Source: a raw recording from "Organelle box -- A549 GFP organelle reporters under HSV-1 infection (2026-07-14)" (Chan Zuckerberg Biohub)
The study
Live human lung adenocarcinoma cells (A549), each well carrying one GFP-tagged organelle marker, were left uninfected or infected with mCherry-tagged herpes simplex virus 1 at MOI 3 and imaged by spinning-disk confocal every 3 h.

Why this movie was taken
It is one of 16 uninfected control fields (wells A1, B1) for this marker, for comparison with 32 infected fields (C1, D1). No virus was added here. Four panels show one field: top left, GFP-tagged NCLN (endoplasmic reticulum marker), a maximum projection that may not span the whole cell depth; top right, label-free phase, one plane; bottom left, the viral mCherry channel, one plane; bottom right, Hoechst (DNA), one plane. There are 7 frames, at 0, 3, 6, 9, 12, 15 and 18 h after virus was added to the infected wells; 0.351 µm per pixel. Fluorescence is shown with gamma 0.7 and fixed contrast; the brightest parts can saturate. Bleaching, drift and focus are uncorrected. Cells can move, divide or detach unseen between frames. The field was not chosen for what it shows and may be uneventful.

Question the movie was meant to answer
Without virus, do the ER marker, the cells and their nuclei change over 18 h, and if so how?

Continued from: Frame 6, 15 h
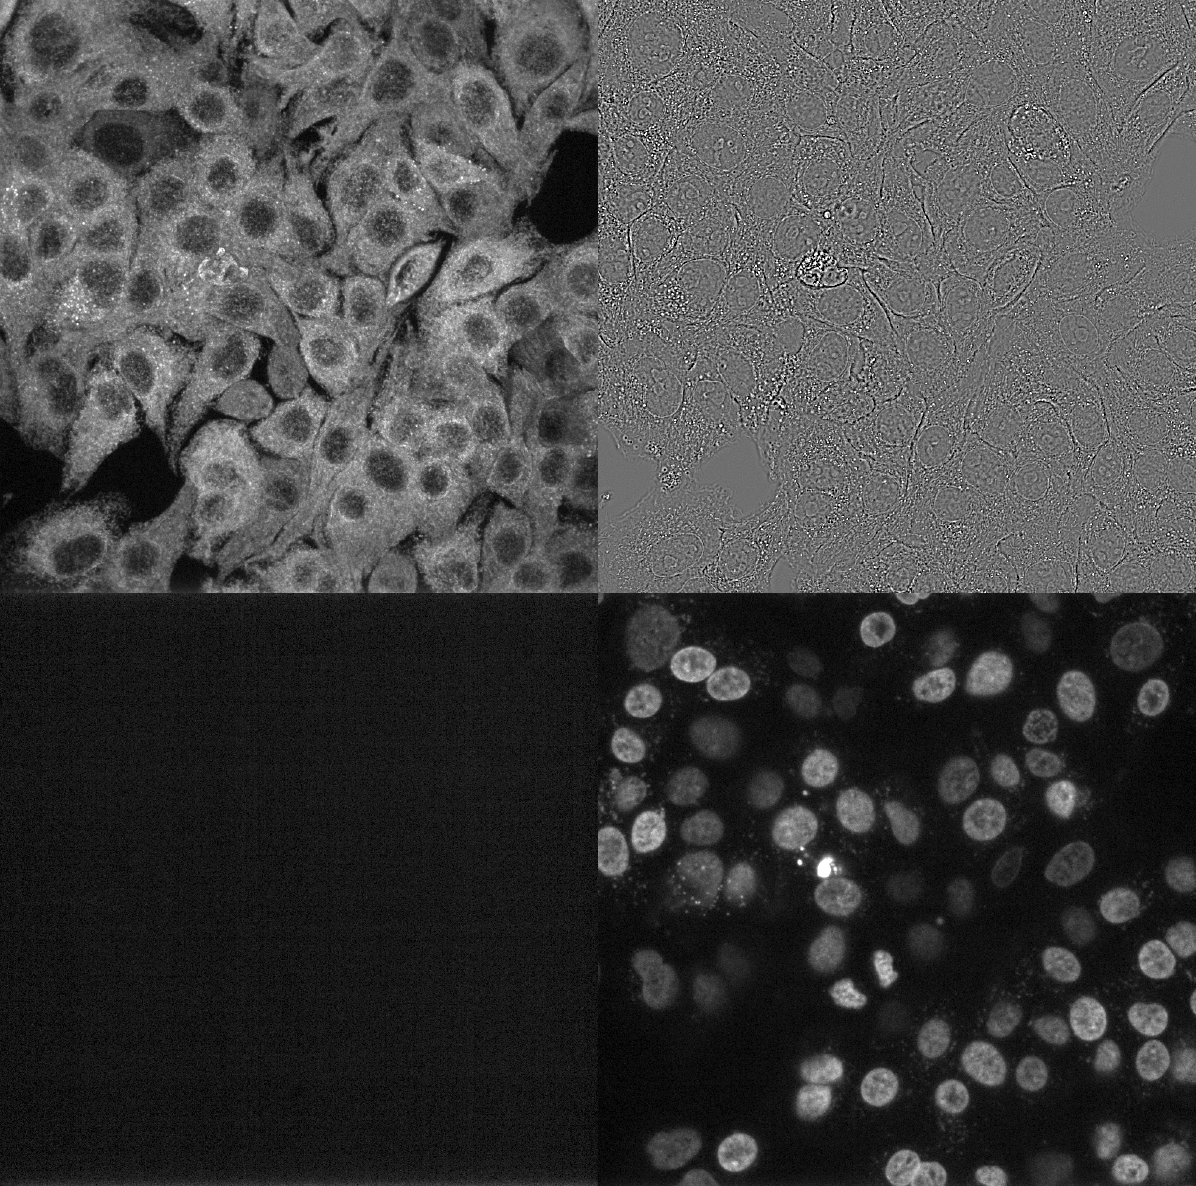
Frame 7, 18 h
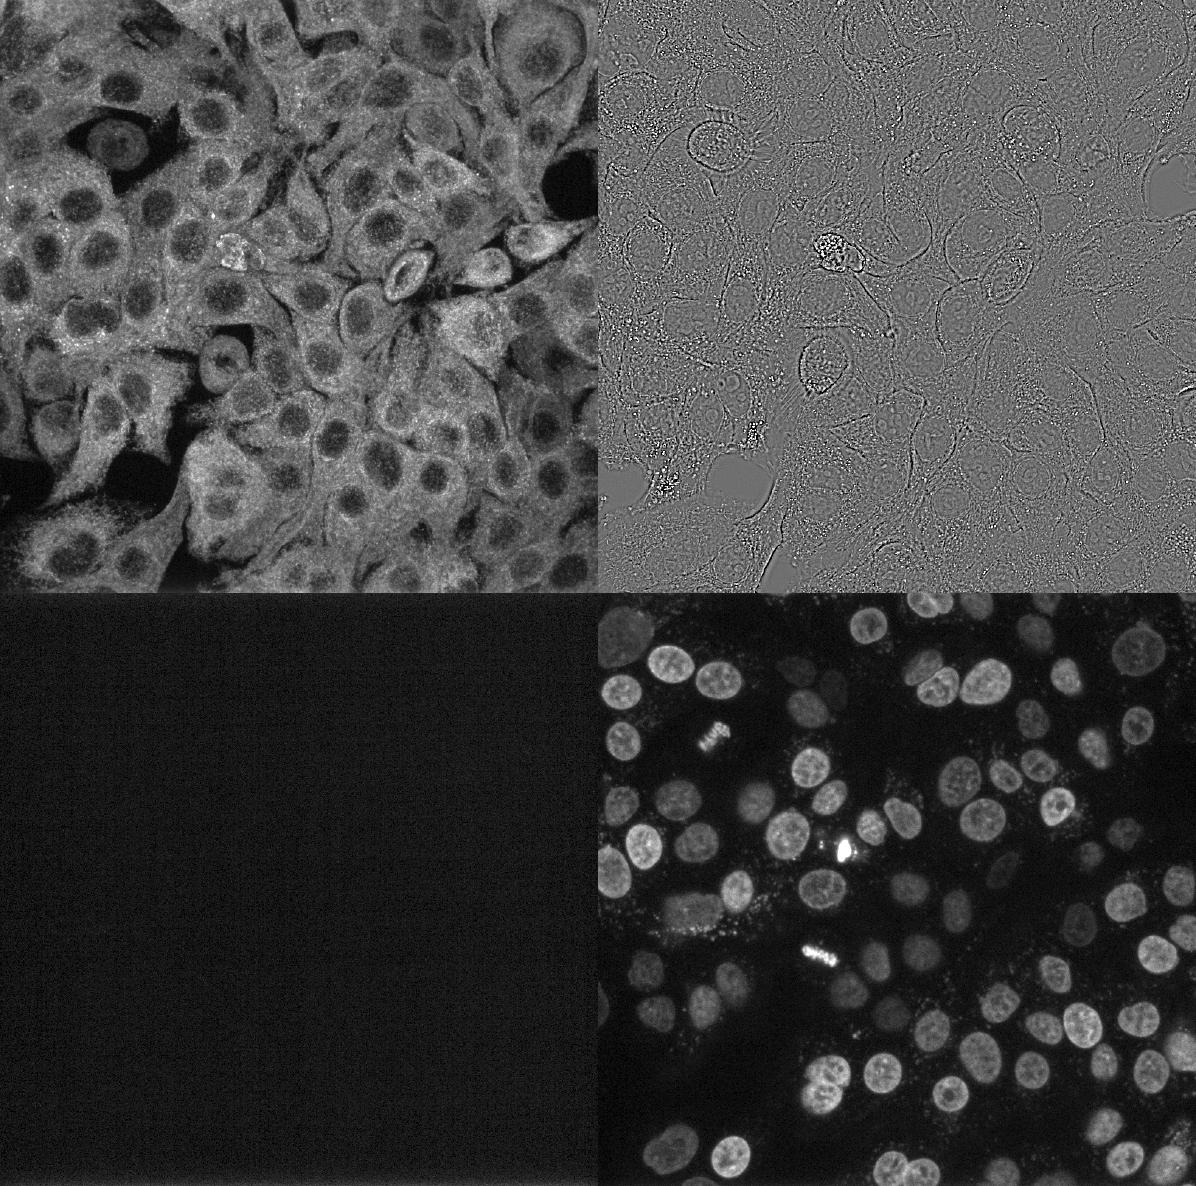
The sheet is still proliferating at 18 h, and two cells are now caught in metaphase. Each has swapped an interphase nucleus for a bright, narrow chromosome plate and rounded up, pulling away from its neighbours. In the lower one, NCLN forms a ring around a darker centre, probably ER kept outside the spindle region, which in other human cells is free of endomembranes (PMC10336565). The upper one was already NCLN-poor and stays dim although rounded, which points to an expression difference between cells.

The telophase pair now has smooth oval nuclei, confirming that it completed division. Three more divisions probably went unseen: one large nucleus beside the dead cell became two, another above the right-hand gap became two of about half its area, and the NCLN-bright cell by that gap became two compact, bright cells, so high marker level was apparently inherited.

Spreading cells shrink the right-hand gap and split the lower-left one. The dead cell's condensed DNA persists within a smaller remnant. Over 18 h without virus, ER changes mainly with division, migration and one clear death, while interphase ER stays ordinary and viral mCherry absent.

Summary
A549 cells form a motile, proliferating sheet, and the NCLN-marked ER is carried along as each cell spreads, rounds up or divides. At 0 h the sheet was subconfluent, with ER extending to thin cell edges around mostly oval nuclei. Paired nuclei replacing single large ones indicate about eleven divisions: one by 3 h, four by 9 h, one by 12 h, two by 15 h and three by 18 h. Mitosis itself was caught twice: one of the 15 h pairs was in late telophase and had smooth interphase nuclei by 18 h, and two further cells were in metaphase at 18 h. Daughters contained ER, so it was partitioned with the cytoplasm. ER-filled protrusions cut the bare substrate from about 24% of the field to about 4%: the bottom gap closed by 15 h, the right-hand gap shrank more than tenfold and the lower-left one was split by 18 h. One interior cell died between 3 and 6 h, probably by apoptosis; its condensed DNA compacted by 9 h, then persisted little changed to 18 h while its NCLN-bright remains fragmented between close neighbours. An edge nucleus was bright and angular from 0 h and rounded somewhat by 12 h, but its cell stayed intact to 18 h, so it was not a second death.

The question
Partly answered. Without virus, cells and nuclei change considerably, but through division, crowding, migration and one clear death (6 h). Across 0–18 h, interphase ER keeps the same broad layout: it fills the cytoplasm and is dimmer over nuclei. It departs from this in the telophase daughters (15 h), the rounded metaphase cells (18 h) and the dead remnant. I saw no sheet-wide nuclear enlargement, chromatin loss or ER collapse, and viral mCherry stays absent. The 3 h dimming, recovered by 6 h, was probably optical. Typical NCLN signal also ends about a quarter below 0 h, mostly lost by 9 h, with similar falls in two other control fields; bleaching and thinning of cells cannot be separated, so this is not evidence of ER loss. Fine ER structure, ER amount and exact division rates remain unresolved, because projection, focus and 3 h gaps limit them; this is also only one of 16 control fields.

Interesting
1. NCLN level seems to be a lasting property of individual cells. One dim cell is at about 0.6–0.8 of its surroundings from 0 h to 15 h and stays dim in metaphase at 18 h, while a bright cell (about 1.3–1.6 times its surroundings at 9–15 h) gives two bright daughters. This could reflect inherited transgene expression, although the daughters' compact shape may add to their brightness. Moderately sure; test by tracking lineages with a second ER marker and a volume dye.

2. The sister cells born by 3 h, clearly separate at 6–9 h, have touching nuclei within what looks like one NCLN-bright outline from 12 h to 18 h. Overlap is likeliest; fusion, or late regression of an incomplete cytokinesis, is possible. Low confidence; test with a membrane marker, z-stacks and photoactivated cytoplasmic GFP.

3. A cell spread at the edge of the right-hand gap until 6 h narrows into a bright-rimmed lens by 12 h, after an NCLN-bright neighbour moves in beside it, and shortens further by 18 h. Its nucleus, already dim in the Hoechst plane, becomes fainter still relative to others at 15–18 h. Crowding may be squeezing it upward, perhaps toward extrusion, though it is not seen to leave. Low to moderate confidence; test with z-stacks, a caspase reporter and different seeding densities.

